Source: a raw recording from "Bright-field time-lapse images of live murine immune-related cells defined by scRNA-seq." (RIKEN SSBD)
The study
The depositors filmed single live mouse cells in bright field, then isolated each with an automated cell picker and assigned its type by single-cell RNA sequencing. One set covers three cell lines (T cell, leukemia, hematopoietic progenitor), apparently imaged as a mixture (inferred from the file name); another covers primary blood CD4+ T, CD8+ T and B cells.

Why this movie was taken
It is one of many recordings in a collection pairing label-free movies with sequencing-defined cell types, and was not chosen for any event. This cell was typed as the hematopoietic progenitor line. No treatment, stimulus or control is recorded; medium, temperature and substrate are unknown. Single greyscale panel, transmitted light, one focal plane, 20x objective; brightness is optical contrast and depends on focus, not a reporter. 30 frames, 1 min apart, 0 to 29 min. The field is 32 x 32 µm (0.08 µm per pixel as shown, enlarged 4x from 0.32 µm pixels), with fixed contrast and no frames dropped or averaged. The crop appears re-centred on the cell in each frame (inferred), so travel across the dish cannot be measured.

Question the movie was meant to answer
What do the outline, internal texture and orientation of this cell look like over 29 min, and do they change?

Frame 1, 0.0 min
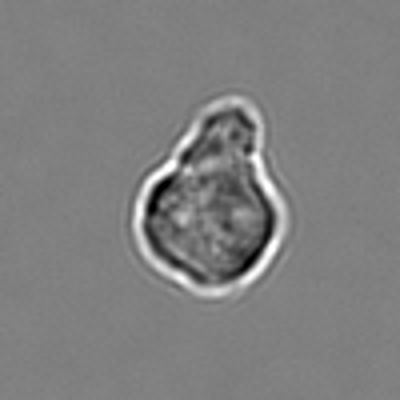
The cell is a single mouse hematopoietic progenitor, from a line whose identity was assigned afterwards by sequencing. Cells of this kind generally grow in suspension or loosely attached, with a large nucleus in a thin layer of cytoplasm. Beneath the membrane, an actin-myosin cortex sets the shape: even tension rounds the cell up, while local weakening, contraction or actin assembly lets one side bulge out, and in other leukocytes the uropod at the rear is also a lasting protrusion. With no label and no stimulus recorded, the movie asks how this outline, interior and axis behave over half an hour of unprovoked activity.

The progenitor starts out polarised. A rounded body about 12 µm across carries one blunt protrusion, roughly 5 µm wide, set off by a shallow neck, making the cell about 16 µm long. Dark granules lie inside the protrusion, so it already holds cytoplasm and probably organelles, unlike a newly formed, clear bleb. The nucleus probably fills much of the mottled body, but its border cannot be made out. The continuous, sharp edge gives no sign of rupture. One frame cannot tell a leading pseudopod from a uropod or a slowly retracting bulge; a late stage of unequal division also seems possible but less likely, given the broad neck.

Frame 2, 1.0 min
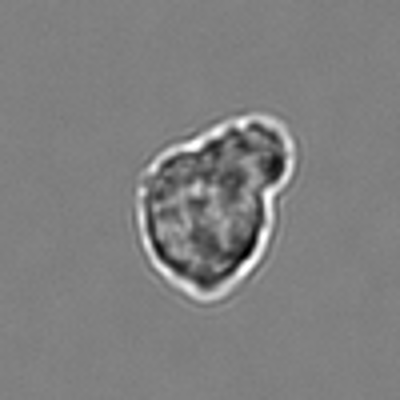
The progenitor is actively remodelling its cortex, and within a minute the protrusion has bent sideways and become stubbier instead of simply pulling in. It leans about 25° further to one flank. On the outer side of the bend the neck has smoothed into a nearly straight edge, while on the inner side it has sharpened into a notch. The body has also narrowed to about 11 µm and its far end tapers more to a point, so the whole cell did not just turn as a rigid object.

The cell is also travelling. Although the crop follows it, the fixed background texture slides past, giving about 9 µm in this minute, roughly at right angles to the knob and toward the side to which the knob now leans. Crawling and being carried or rolled by the medium are both possible, so rolling could contribute to the bend.

Uneven actomyosin tension would produce the new outline, with contraction probably stronger at the notch and relaxed cortex filling the opposite flank. Dark material now sits against the membrane beside the notch, and the mottling has rearranged, so cytoplasm probably shifted too, though focus may contribute. The neck stays broad and shows no symmetric furrow, making division less likely. Front and rear remain undecided, as the knob neither led nor trailed.

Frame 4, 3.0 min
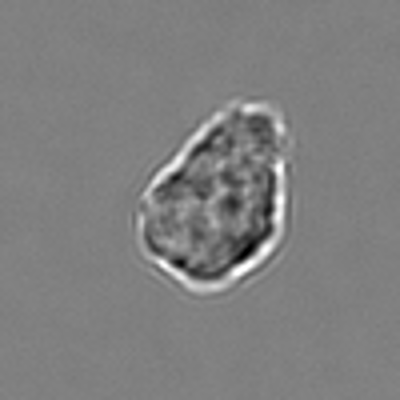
The progenitor has absorbed its knob into the body, erasing the neck while keeping nearly the same long axis. Most of this happened in the first minute: the notch opened out and the cell became a blunt, nearly parallel-sided oblong. In the second minute the former knob end narrowed again and the opposite end broadened, leaving a smooth teardrop about 16 µm long and 11 µm at its widest.

The tight cortex at the notch probably relaxed, letting cytoplasm move through the widened base; renewed contraction along the flanks could then have tapered that end. The dark material beside the notch is gone from there, which fits such mixing, although focus may contribute. So the neck was a passing constriction, which argues further against division. Persistence of the narrow end suggests that polarity outlasts individual shape changes.

Meanwhile the cell covered another 18 µm or so, still roughly broadside to its long axis. A crawling leukocyte usually advances along its polarity axis, so this sideways motion hints that the cell is being carried or rolled, and it does not identify the narrow end as front or rear. Beside the tip, the edge now fades over a short stretch, perhaps a thin ruffle or small bulge, or membrane tilted out of focus.

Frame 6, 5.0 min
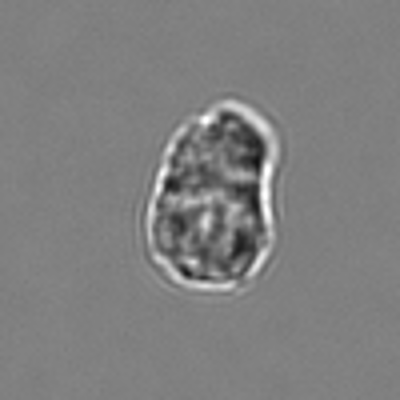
The progenitor has pushed out a new knob at the same narrow end, then widened its base until knob and body nearly merge. By 4 min a rounded cap about 6 µm wide, bounded by a notch on each side, covers the stretch where the edge had faded, which favours a small bulge as the earlier explanation. Cortex there probably weakened or assembled actin while a contractile collar formed below. The cap contains dark granular material, so it was not an empty bleb.

A minute later one notch remains near the tip, while the opposite flank is concave closer to mid-cell. If that is the same constriction, cytoplasm has moved through it into the knob, as when amoeboid leukocytes squeeze through a ring. The knob was not leading, however: the cell travelled only about 2 µm while the knob formed, then about 11 µm as its base widened, at 70-100° to the knob. The knob's formation therefore gives no support for it as the front.

The body has narrowed to about 10 µm, its texture has rearranged and the axis has turned some 30°, away from the side of travel, though out-of-plane rolling could contribute. The one-sided waist does not suggest a division furrow.

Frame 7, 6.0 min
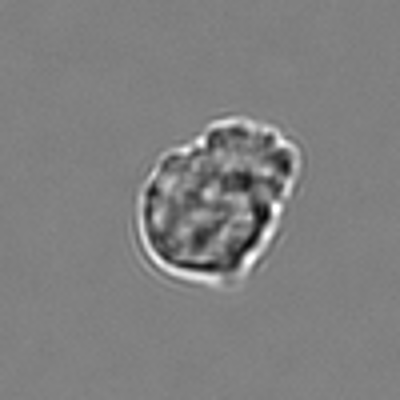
The progenitor has shortened and rounded up, while the end that carried the knob has broken into several small lobes. The cell is now about 14 by 11 µm, down from roughly 15 by 10 µm. Two bulges, the larger about 5 µm wide, share that end between sharp notches, and a shallower swelling lies on the adjoining flank. The opposite end is a smooth, rounded cap.

Activity is thus concentrated in one half, probably where cortex is weaker or more actively assembling actin, with contracted patches pinching the notches. The lobes contain dark material, so they may be filled blebs or ruffles. Their clustering at this end favours it as protrusive, but it does not lead: the cell moved only about 2 µm in this minute, and not toward the lobes. The separate notches weaken my earlier idea of one ring with cytoplasm squeezing through it.

The axis has swung back by roughly 30-45°, undoing the previous minute's turn, and the texture has rearranged, so rolling may have contributed. At the edge of the smooth cap, the outline fades at one small corner, possibly membrane out of focus.

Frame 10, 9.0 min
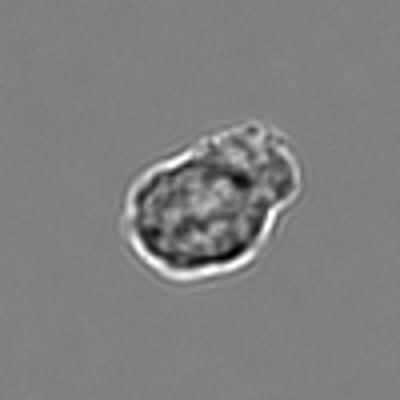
The progenitor has withdrawn its lobes, rounded up and built a new protrusion at the same end, so the site of activity outlasts each bulge. By 7 min the lobes had merged into a ragged, granular half about 10 µm wide opposite a smooth cap. A minute later most of the cell was a smooth oval, with a thin, clear-looking cap beyond a dark, nearly straight boundary. By 9 min that end had become a granular lobe about 7 µm wide, with a notch on one flank and a finely frilled edge.

This sequence fits a bleb, in which membrane lifts off the cortex before granular cytoplasm enters. The dark patch at the lobe's base could be leftover cortex or the nuclear edge. A ruffle tilted out of focus could also look clear, and the frilled edge suggests actin-driven ruffling too. My earlier argument that granules rule out a bleb origin now looks too strong, since in other cells blebs expand within about 10-30 s [PMC4632591] and filling could easily fall between frames.

The axis swung one way, then back past its start, so there is no steady turn yet. The cell moved about 12 µm over these 3 min, again mostly broadside to the active end, so that end is protrusive without leading.

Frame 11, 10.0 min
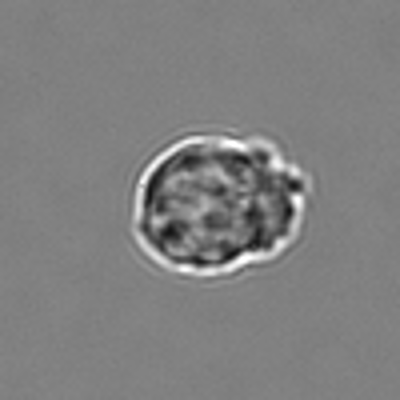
The progenitor is pulling its lobe back in, and the excess surface there now sits in small knobs. The cell has shortened from about 15 to 14 µm. The lobe is now a low, granular cap, its former notch only a shallow dent, and the frilled edge has given way to two knobs about 1.5 to 2 µm wide with dark centres.

In retracting blebs of other cells, actin and myosin rebuild a cortex under the bare membrane, and its contraction wrinkles the surface. That could explain these knobs, as could new small blebs or collapsing ruffles. The lobe's edge has also become as sharply outlined as much of the body, which fits a thicker, rounder margin, though focus may contribute. The dark patch at its base has broken up or moved, making a fixed nuclear edge there less likely.

The active end has swung about 30°, yet the opposite side stays smooth, so polarity still outlasts the individual protrusions.

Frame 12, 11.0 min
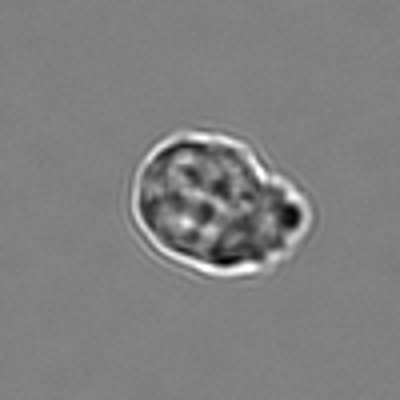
The progenitor has reversed the retraction and narrowed the same end into a blunt lobe again. The lobe is about 7 µm wide at its base and projects some 3 µm, while overall length stays near 14 µm, so the cell has redistributed its volume more than it has extended. The two knobs are gone: the flank that carried one has flattened into a nearly straight edge ending in a sharp notch. Contraction there probably drew the surplus membrane back in, and cytoplasm could have been pushed toward the tip.

A dark, round spot about 1.5 µm across now lies just inside the tip. It may be the dark centre of the outer knob, enclosed as the knob merged, or a vesicle or granule carried in; a small bulge seen end-on could look similar. The lobe's opposite margin is faint and uneven, so ruffling or small blebs may persist there.

The active end has turned a further 25° or so in the same sense as in the previous minute, and the body's texture has rearranged, so rolling remains possible. The smooth cap still lies opposite.

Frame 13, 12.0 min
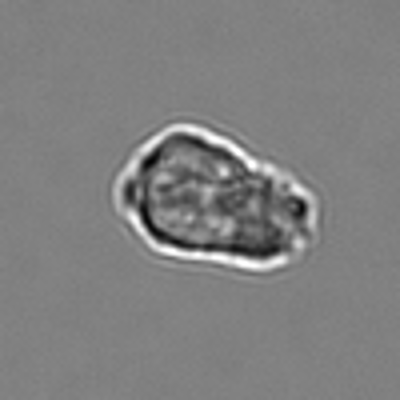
The progenitor has lengthened from about 14 to 16 µm and narrowed from about 11 to 10 µm, and for the first time it has raised a distinct bulge on the formerly smooth cap. The bulge is about 3 to 4 µm wide and projects roughly 2 µm, with a dark band crossing its base in line with the body's margin. This resembles a bleb, with membrane lifted off a cortex that still spans the gap, though the band could also be the nuclear edge. Both flanks have flattened, so contraction there probably raised internal pressure and pushed cytoplasm toward both ends.

The original active end has broadened into a blunt, frilled lobe, so activity has spread rather than switched ends. My view of the opposite cap as stably quiet now needs softening.

The round spot near the lobe's tip persists with a paler centre, which favours a discrete vesicle or granule, although a small bulge remains possible. The body's coarse mottling has become finer, which a focus shift could explain.

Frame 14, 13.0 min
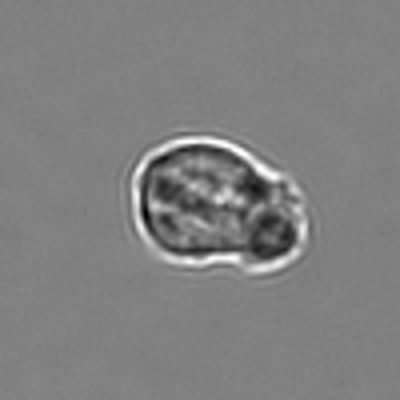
The progenitor has withdrawn the bulge on its opposite cap within a minute and concentrated its protrusion at the original end again. That cap is once more a smooth arc, and the cell has shortened from about 16 to 14.5 µm. Such a short life fits a small bleb whose membrane was drawn back by a rebuilt cortex. The far end can therefore protrude, but here it did not sustain the bulge, so polarity looks biased rather than absolute.

The active end has divided its activity. One side now forms a rounded, dark lobe about 4 µm across, set off by a step in the flank and a pale arc at its base, while the other side stays finely frilled. Contraction at the step probably pushed granular cytoplasm into the lobe. The arc could be residual cortex, or the edge of a lobe partly overlapping the body. The round spot near the tip can no longer be identified, so its nature remains open. The one-sided indentation still does not resemble a division furrow.

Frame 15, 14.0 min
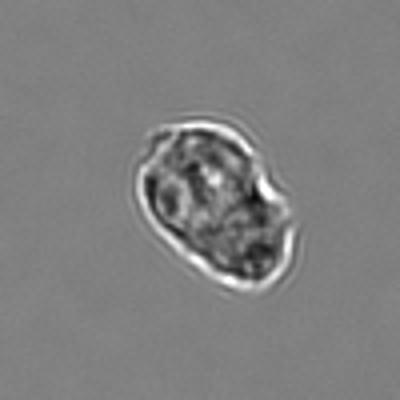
The progenitor has merged its dark lobe into a broad, tapering end and moved the indentation to the opposite flank. The step that set the lobe off has smoothed into a long, nearly straight edge, and the pale arc at its base is gone, while a concavity now cuts in beside the formerly frilled side. Cortical tension probably relaxed at the step and rose on the other flank, letting lobe and body cytoplasm join. Dark granules still fill the tip. A small bump, with a short faded stretch of edge, is all that remains of the frilled side, so ruffling there has probably subsided.

The opposite cap has also raised a shallow, faint bulge, about 4 µm wide and 1 µm high, with a pale line across its base. This suggests another small bleb over residual cortex, although a membrane fold is possible. That end therefore protrudes repeatedly, making the earlier bulge less of an exception.

The axis has turned about 35° and the interior has rearranged while the cell travelled nearly 8 µm, so rolling may contribute. The turn leaves the active end pointing along the direction of travel. Alternating one-sided indentations continue to argue against division.

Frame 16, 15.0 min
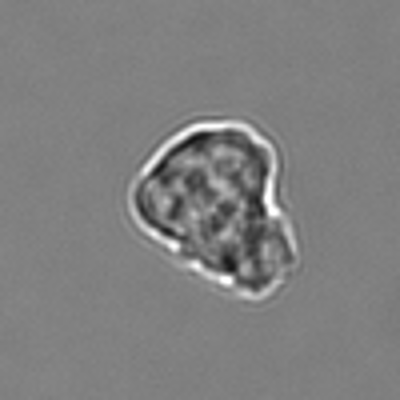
The progenitor has drawn cytoplasm back into its body and pinched the active end into a distinct lobe again. The body has widened from about 10 to 12 µm while the cell shortened by about 1 µm, and the lobe is roughly 5 to 6 µm wide and 4 µm long. The concavity remains on the same flank as a minute ago, but now forms a longer curve ending in a notch closer to the tip, with the body swelling above it. Sustained contraction at this flank, with relaxation of the body cortex, could produce both changes.

The cell travelled about 11 µm in this minute with the lobe on its leading side. That would fit a pseudopod, but the lobe was drawing in rather than extending, so passive carriage is at least as likely.

The lobe is paler and its outer edge fainter, so dark granules may have moved back or shifted out of focus, leaving a thinner, perhaps ruffling, margin. The other flank has a small kink and a faded stretch of edge, possibly small blebs or folds. This makes the neck slightly two-sided, but it is too uneven to suggest a furrow.

The opposite cap's bulge has gone, so protrusion there has again been brief.

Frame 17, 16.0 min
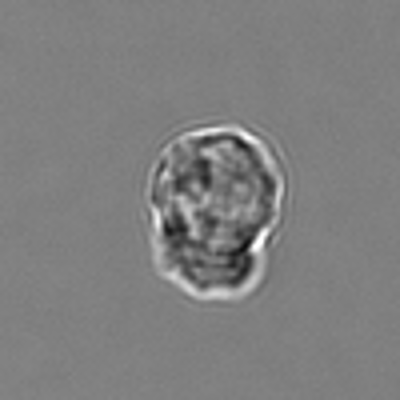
The progenitor has shortened and narrowed, and its active end has spread from a slim lobe into a broad, low one. The cell is now about 14 by 10.5 µm, against 15 by 12 µm, and the lobe is some 8 to 9 µm wide at its base and 3 to 4 µm long. The notch persists on the same flank, probably held by contraction there, while the other flank's kink has smoothed into a soft, blurred margin, suggesting that cortex relaxed or ruffled.

Dark, roughly parallel bands now cross the lobe's base. They could be residual cortex left by stepwise blebbing, or membrane folds, though defocused edges could also produce such lines, and the whole cell is softer in this frame.

A thin, clear blister, about 1 µm high with a pale inner border, has appeared on the body's flank, resembling a small bleb away from the main lobe. The axis has swung a further 20-40° and the mottling has rearranged while the cell travelled almost 12 µm on an unchanged heading, away from which the lobe is now turning. Its outlined area also fell by about 13%. Rolling is therefore a good candidate for the wider lobe, the narrower body and the turn.

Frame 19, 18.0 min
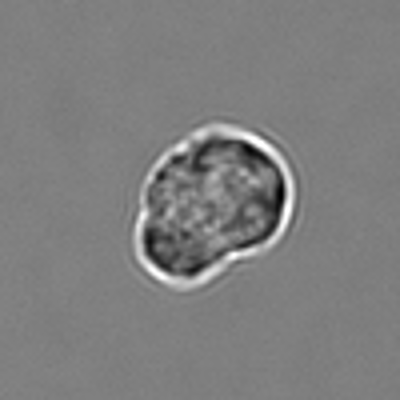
The progenitor has filled out one side of its active end, turning a ragged margin into a single smooth lobe. By 17 min a dark knob about 4 µm wide projected beside a finely beaded stretch of edge, with a notch flanking each side of the end. A minute later the knob and beaded stretch had merged into a blunt lobe about 8 µm wide, and the notches had softened into shallow dents. Cytoplasm probably flowed into the ruffled or blebbing side as a continuous cortex formed there.

The axis tilts about 35-40° more, yet the line between the notches has turned only about 10° since 17 min, so much of that tilt probably comes from uneven protrusion. Some rolling remains possible, because the cell travelled about 20 µm in these 2 min; the lobe now lies across the direction of travel. The neck is now two-sided but not narrowing, which still disfavours division.

The dark bands disappeared within a minute, fitting short-lived residual cortex, though focus may contribute. The flank's blister has flattened, while a dark hook now runs inward nearer the smooth cap, perhaps a membrane fold.

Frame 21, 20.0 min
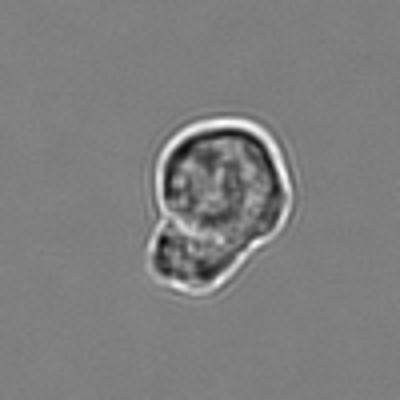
The progenitor has tightened one side of its neck, so its active end is again a distinct lobe on a rounded body. By 19 min both shallow dents had become notches, with a pale arc between them. A minute later one notch had deepened and a pale line ran from it about 4 to 5 µm inward, while the opposite notch had opened into a gentle concavity. Contraction probably strengthened on the first flank and relaxed on the second. The line could be infolded membrane, residual cortex or the edge of a lobe overlapping the body.

Briefly, this neck looked like a furrow, but it stayed about 7 to 8 µm wide and became lopsided, so division remains unlikely. The cell also kept travelling, about 13 µm in 2 min with the lobe held out to one side, whereas a dividing cell usually rounds up first.

The lobe keeps its dark granules, though its tip is now uneven, probably ruffling or beginning to retract. A dark curved band in the body, parallel to the pale line, may mark a nucleus held back by the neck. The flank above the concavity now bulges at a blunt corner, perhaps filled by displaced cytoplasm. The inward hook has vanished, fitting a transient fold.

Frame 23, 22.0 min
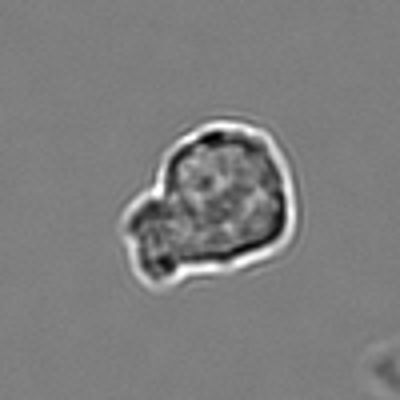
The progenitor has first rounded its lobe into a compact knob, then split the knob's tip and flattened the body beside it. By 21 min the lobe had narrowed to about 6 µm, its uneven tip had smoothed, and a dark arc crossed its base. This fits a tighter collar with cytoplasm filling the knob, so the uneven tip at 20 min was not the start of withdrawal.

A minute later the arc and the inward pale line were gone, leaving a broad connection about 7 µm wide. The lobe now ends in two blunt corners either side of a small dent, probably new local bulges or ruffles. The blunt corner on the flank has become a long, straight edge, suggesting tension there, while a shallow bulge may be lifting from the opposite cap.

The short-lived lines favour folds or residual cortex, and the lost dark band weakens my nuclear-edge reading. The axis swung about 30°, so rolling may contribute. The cell moved about 16 µm against the fixed background in these 2 min, with the lobe out to one side. An unfocused object has come into view ahead of it, at a distance and without contact; the cell's own travel is enough to account for its appearance.

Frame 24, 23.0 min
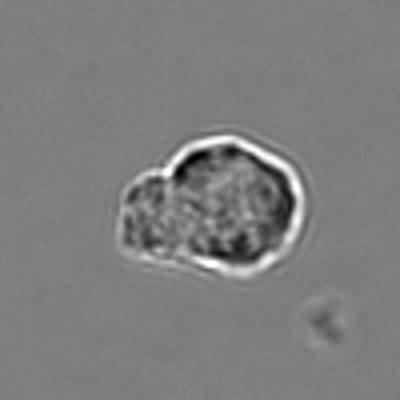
The progenitor has merged the two corners of its split tip into one broad, low lobe, so the dent at 22 min was a passing irregularity, not a lasting division of the active end. The lobe is now about 7.5 µm wide and 4 µm long, with a continuous front and scattered dark granules. Its margin is much fainter than the body's, which suggests that it has thinned and flattened, though focus may contribute.

One notch has stayed sharp, probably held by contraction, while the opposite side of the neck has a faint, finely beaded edge, perhaps ruffles or small blebs. Beyond it, the long straight flank has rounded outward and dark clumps lie beneath it, so tension there has probably eased and let cytoplasm move in. The possible bulge on the opposite cap did not develop.

The active end has turned about 25° further in the same sense as in the previous minute. The unfocused object is now within roughly 5 µm because the progenitor has travelled nearly 7 µm toward it; the object itself stayed put against the background texture. The lobe points away from the object and is swinging toward the trailing side of the cell.

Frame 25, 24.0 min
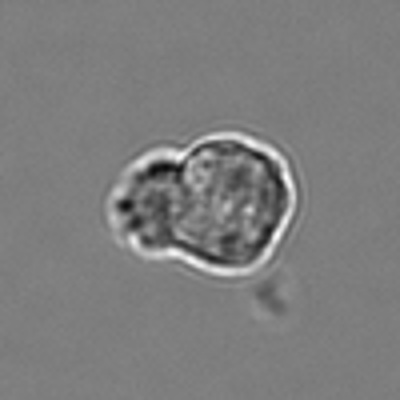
The progenitor has shifted volume from its body into the active end, rounding the thin lobe into a thicker one without lengthening the cell. The lobe has grown from about 4 to 5.5 µm long while the body has shortened and overall length stays near 15 µm. A strong, continuous rim now replaces the faint, beaded side margin, so cortex has probably re-formed there as cytoplasm filled the lobe, although tilt or focus may contribute.

The flank opposite the persistent notch has also curved inward, making the neck two-sided again, probably through contraction on both flanks. It remains about 7.5 µm wide, so it gives no new support for division.

Three dark spots, each about 1 µm across, line the lobe's tip, where the edge is still faint and scalloped. They could be granules carried forward, or small blebs or ruffles. On the opposite cap, part of the margin has straightened, suggesting local tension.

The cell has moved about 5 µm further and is now within about 2 µm of the stationary unfocused object, still without visible contact. The lobe grew on the trailing side, which at this moment suits a uropod or dragged bulge better than a leading pseudopod.

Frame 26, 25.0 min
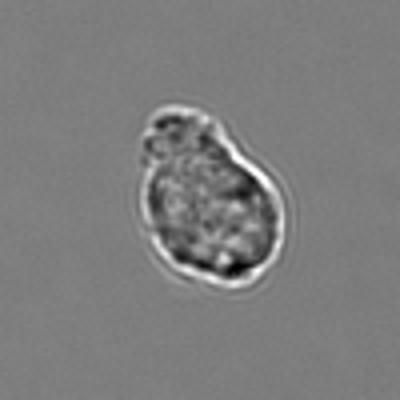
The progenitor has swung its active end about 65-70°, the largest one-minute turn so far and in the same sense as before, while returning volume from the lobe to the body. The lobe has shortened from about 5.5 to 4 µm and the body has lengthened, so total length rises only slightly, to nearly 16 µm. The formerly notched flank is now a shallow, nearly straight slope, and a sharper notch has formed on the other side. Relaxation on one flank and contraction on the other would tilt the lobe, but so large a turn probably includes whole-cell rotation or rolling. The cell travelled about 7 µm meanwhile, with the lobe behind.

On the newly notched side, the lobe's strong rim has broken into knobs about 1 µm across that project from the outline. This favours small blebs or ruffles over carried granules for at least some of the earlier tip spots.

The unfocused object is no longer visible on its own. If it stayed where it was, the cell has moved over it, and it would now lie at the edge of the opposite cap, just where dark material has appeared. That dark patch may therefore be the object, touched or overlapped by the cell, although clustered organelles or tilted cortex remain possible.

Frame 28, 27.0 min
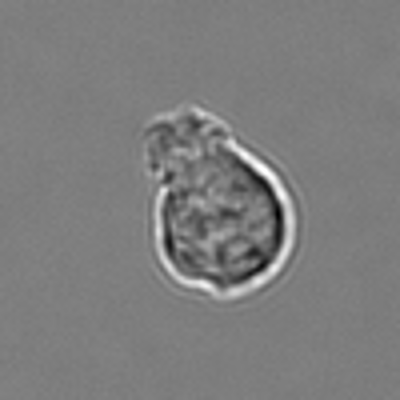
The progenitor has spread its surface activity across the whole active end and down one flank, then gathered it back into a lobe within a minute. By 26 min the lobe's strong rim had broken into a finely frilled, granular margin about 9 to 10 µm across, the neck had disappeared and the cell had shortened from nearly 16 to about 14 µm. Cortical tension there probably fell as many small ruffles or blebs formed. By 27 min the lower part of that flank was smooth again, ending in a sharp notch, and the lobe was about 7 µm wide and faintly edged. Curved folds inside it mildly favour ruffles, though collapsed blebs could look similar.

The body kept a continuous rim, and the rapid recovery argues against general blebbing of a dying cell. The axis has hardly moved since 25 min, so that large turn was held.

Travel has slowed, to about 5 and then 2 µm per minute. The dark material at the opposite cap was gone by 26 min, which fits the cell having moved past the stationary object there. The object should now lie under the frilled flank, so some grain at that edge may belong to it, and a snag on it could have slowed the cell. The opposite cap now has a small dent with a dark line beside it, perhaps a local contraction or fold.

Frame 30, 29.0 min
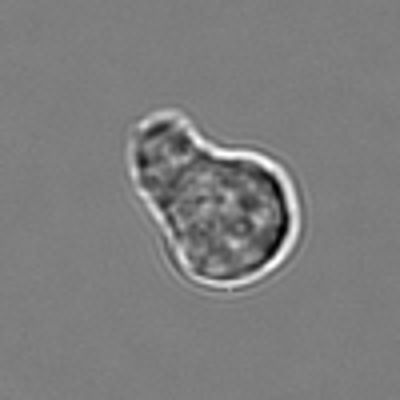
The progenitor has gathered its ruffled end into a narrow, smooth-edged knob, ending with much the same form it had at the start. By 28 min a strong rim had replaced most of the frilled margin, the old notch had straightened and a new one had formed on the opposite flank. A minute later that notch had widened into a smooth concavity and the lobe had narrowed from about 7 to between 5 and 6 µm, with total length near 16 µm. Cortex probably re-formed over the ruffles while contraction shifted between flanks, pushing cytoplasm into the knob.

This happened with the cell almost at rest: it moved only about 1 µm in each of these minutes, so the remodelling does not depend on travel or rolling. Whether the cell has settled, adhered or caught on the object it crossed cannot be told.

A dark arc now rounds off the body at the knob's base. It could be the nuclear edge, but similar lines vanished within a minute, so residual cortex or a fold is equally possible, as is the overlapped object nearby. The opposite cap's dent disappeared, fitting a passing fold.

Over 29 min, outline, texture and axis kept changing, yet one end stayed the main site of protrusion. The neck never progressed to division; whether that end is front or uropod remains unresolved.

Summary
This progenitor behaves as a polarised cell whose contractile cortex is continually reworked. Uneven actomyosin tension probably pinches and relaxes the flanks, moving granular cytoplasm between a rounded body and one protrusive end. The cell began with a knob (0 min), absorbed it (1–3 min) and formed another (4–5 min). That end split into lobes (6 min), then produced a clear cap that became granular within a minute (8–9 min), consistent with a bleb filling. It retracted and re-extended (10–11 min).

The opposite cap bulged briefly at 12 and 14 min. From 15 to 25 min, notches shifted between flanks while the active end alternated between ragged margins and smooth lobes. Frilling spread widely at 26 min, and a narrow knob returned by 29 min. Length stayed near 13.5–16.5 µm. The neck never narrowed progressively, so division is unlikely. Sustained remodelling and a continuous body rim suggest a living, active cell.

The cell also travelled. Against the fixed background texture it moved about 165 µm in 29 min on a nearly straight path, at up to 12 µm per minute (4–5 and 14–18 min), and almost stopped after 27 min. From 22 to 24 min it closed on a stationary object, which it then probably passed over. The active end lay mostly across the direction of travel at first, ahead of it near 14–15 min and behind it by 24–25 min, so it was neither a constant front nor a constant rear.

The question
The movie answers this partly. Outline is answered clearly: it changes every minute around a recurring body-and-lobe plan, with similar pear shapes at 0 and 29 min, lobes at 9 and 22 min and a tapered oblong at 14 min.

Orientation changes too. After swinging to and fro for the first 9 min, the active end turned almost steadily in one sense until 25 min, with a small reversal at 18–21 min. Its net turn over the movie is about 300°, if the notes followed the same end throughout. Turning, rolling and a shifting protrusion site cannot be separated.

Texture stays mottled and granular but rearranges. Focus and tilt leave the cause uncertain, and the nucleus was never securely identified.

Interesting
1. The active end's near-full net turn happened while the heading barely changed, which argues against curved migration and for whole-cell rotation, rolling or a polarity site moving around the cortex. Much of the travel may be passive: in three other recordings from other plates the cell drifted in broadly the same direction, though a rounded progenitor in a fourth stayed put. In one of those recordings a progenitor with a similar frilled lobe mostly trailed it during its first 12 min or so, as a uropod or a dragged tether would. I am confident in the angle and the path, not in the cause. Tracer beads in the medium, a nuclear label and faster 3D imaging would separate flow, rolling and crawling.

2. Frilled margins repeatedly became smooth lobes (9–11, 17–18 and 26–29 min), and dark lines at lobe bases often vanished within a minute. This could mean that blebs or ruffles are stabilised by new cortex, and it continued at 28–29 min with the cell almost at rest. I am fairly sure of the pattern and unsure of the mechanism. Membrane and F-actin labels imaged every second, with myosin or Arp2/3 inhibition, would test it.

3. The opposite cap bulged at 12 and 14 min, yet each bulge was gone a minute later. Stronger cortex or membrane anchoring there might bias polarity; in several bleb-driven cells ezrin is enriched at the rear, where it suppresses blebs [PMC9337749]. Confidence is low with two events. Labelled myosin and ezrin, and local laser ablation of the cortex, could test this.

